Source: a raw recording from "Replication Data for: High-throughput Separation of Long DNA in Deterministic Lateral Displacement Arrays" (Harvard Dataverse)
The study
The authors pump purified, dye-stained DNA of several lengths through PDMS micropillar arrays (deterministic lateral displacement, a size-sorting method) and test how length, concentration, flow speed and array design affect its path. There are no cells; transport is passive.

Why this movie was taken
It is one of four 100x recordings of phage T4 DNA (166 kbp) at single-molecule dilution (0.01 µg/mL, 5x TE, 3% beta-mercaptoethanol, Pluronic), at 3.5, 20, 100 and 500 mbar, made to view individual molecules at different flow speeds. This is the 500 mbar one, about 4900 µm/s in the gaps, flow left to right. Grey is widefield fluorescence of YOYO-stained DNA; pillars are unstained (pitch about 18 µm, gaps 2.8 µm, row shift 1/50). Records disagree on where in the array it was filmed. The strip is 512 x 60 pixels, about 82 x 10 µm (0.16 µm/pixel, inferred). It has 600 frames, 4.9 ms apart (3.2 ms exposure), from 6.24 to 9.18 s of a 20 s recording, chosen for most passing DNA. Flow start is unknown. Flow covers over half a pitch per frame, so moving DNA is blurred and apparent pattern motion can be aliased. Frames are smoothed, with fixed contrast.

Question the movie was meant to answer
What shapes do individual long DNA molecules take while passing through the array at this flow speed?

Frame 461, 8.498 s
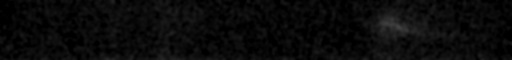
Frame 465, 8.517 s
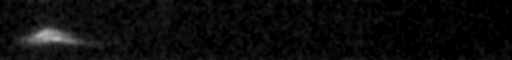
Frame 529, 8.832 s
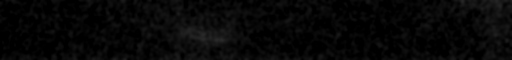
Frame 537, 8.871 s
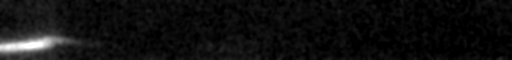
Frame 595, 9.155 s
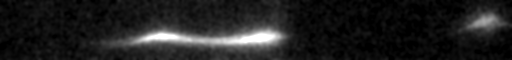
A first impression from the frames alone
Slot-entry speed matches the cross-flow expected from the row shift, so these bodies may be direct tracers of the sorting flow. Seen: compact DNA bodies creep in from the upper side at crest positions at about 0.1 mm/s (notes 11, 13, 17), including faint spots in the third and fourth slots at 8.670 s. The main path climbs slightly toward the upper side going downstream. Established: in a tilted array, each slot passes a flux fraction equal to the row shift. Inference: if slots are as wide as gaps, mean slot speed is about 4900/50, or roughly 0.1 mm/s, which is what was measured. The notes call the fluid nearly still; it may instead be the slow cross-stream that defines the array. The side of entry also fits rows rising downstream, with fluid entering from above and leaving below.

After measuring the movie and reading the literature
DNA specks ride the sorter's slow sideways stream
In one recording of a micropillar DNA sorter, all eight small DNA specks caught between neighbouring pillars moved in the direction, and at roughly the slow speed, expected from the array's 1-in-50 tilt, but whether this holds at other pressures could not be tested.

First, what is missing. The test that would decide this finding is slot speed against pressure. It could not be made: the 100 mbar strip does not show the slot passage, 3.5 mbar has no trackable body, and the single faint speck at 20 mbar moved up at about 7.6 um/s and then down at about 6, against 2-2.4 predicted. Fewer than two crossings were expected in each of the 20 and 3.5 mbar movies, so this neither supports nor refutes scaling. Injected specks were recovered at the right speed, so the method itself works.

Within the 500 mbar movie the observation holds. Eight compact bodies enter four of five slots; 8 of 8 move down and none up, by a detector run the same way in both directions. Speeds are 91-200 um/s, median about 136. One cited example is wrong: the third-slot spot at 8.670 s left slot 1 twelve frames earlier and travelled along the upper wall.

A DLD array with row shift 1/50 must pass one fiftieth of each lane's flow through every slot. In a Stokes model the mean slot speed is exactly gap speed/50, 98 um/s, with 80-140 um/s in the part of the slot that is visible. A single speed fitted to all eight tracks gives 86-121 um/s for tilt x gap speed over the tilts and slot positions tried. Without tilt, model tracers stay in a slow closed eddy; with opposite tilt they leave upward. The direction agrees with rows that rise downstream.

Three results go against a stronger claim. Individual bodies imply gap speeds that differ more than two-fold. Separate straight lines fit the descent better (0.50 px) than the shared model (0.77-0.88 px), so the predicted slowing and speeding within the slot is not shown; only the downstream turn is seen. Lane DNA, at about 2.6 mm/s, is slower than the model centreline, and the measured row slope is 0.028, not 0.02, so speed and tilt cannot be separated.

So direction and order of magnitude are seen in eight bodies in one movie; the cause is inferred, and use as quantitative tracers is untested. Excerpting for heavy traffic affects the count, not the direction.

The source paper passages read do not report slot transit. The nearest paper opened, PMC6110767, already measures transverse velocity and flow lanes in a related device. What is left as new is only that DNA itself shows the stream.

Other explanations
1. Nearly still fluid plus diffusion: under 5%. All 8 go one way, about 3 um in about 30 ms; large DNA would diffuse about 0.25 um (established D about 0.5-1 um^2/s).
2. Closed lane-driven eddy without net crossing: about 5%. Model tracers do not escape without tilt and are several times slower. Elastic shedding of DNA from slot vortices is known at high concentration (PMC10893274); not expected at 0.01 ug/mL but not tested. The up-then-down speck at 20 mbar would suit an eddy or diffusion of a small fragment.
3. Local cross-flow from device edges or array anisotropy that happens to be near 1/50: about 15%. The measured row slope of 0.028 and the disputed filming position leave this open.
4. Out-of-focus or scattered lane light: rejected for the 8 tracked bodies (compact, move in order), but it explains the faint slot glow in the 3.5 and 20 mbar movies.
5. Aliasing: rejected; slot steps are 2-6 px per frame.

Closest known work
Nearest: PMC6110767 (passages read) defines a flow lane as the streamlines passing between successive obstacles and measures longitudinal and transverse velocities by microPIV with simulation. Same principle; differs in sieve geometry, tracers and scale.
PMC6915452 (passages read): microPIV with 0.86 um beads between DLD posts against simulation; no DNA.
PMC10893274 (passages read): DNA accumulates in and sheds from vortices between pillars at high concentration; a different, elastic mechanism.
PMC9611613 (source, passages read): no slot analysis found.
The flux-fraction rule is classic DLD theory (established knowledge; Inglis 2006 seen only in a reference list). What is left as new: only that 8 compact DNA bodies in one movie show this cross-stream.

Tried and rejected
Tests needed and outcome. (a) Direction: signed detector, 8 down, 0 up: passed. (b) Magnitude: shared-speed fit 86-121 um/s against 98: passed, but individual spread is two-fold. (c) Speed profile along the slot: straight lines fit y(t) better: not shown. (d) Scaling with pressure: cannot be run; 1 weak case at 20 mbar disagrees. Injected specks at 20 mbar moving at 1.9 um/s were recovered at 1.8-1.95 um/s (92-100% of frames at 10 grey levels or more, 45% at 5), so the method works there; the real speck passed 5 sigma in 52 of 135 frames. (e) Bead control and two-row view: not in the dataset.
Excerpting or processing: the 3 s window was picked for traffic, which affects counts, not direction. Frames are consecutive, not averaged; 1.5 px smoothing cannot create motion. Saturation of the brightest slot 1 body and hand choice of frames add a few px of error.
Post-entry tracking by nearest peak jumped to lane DNA; only the singly viewed 484-496 track is used.

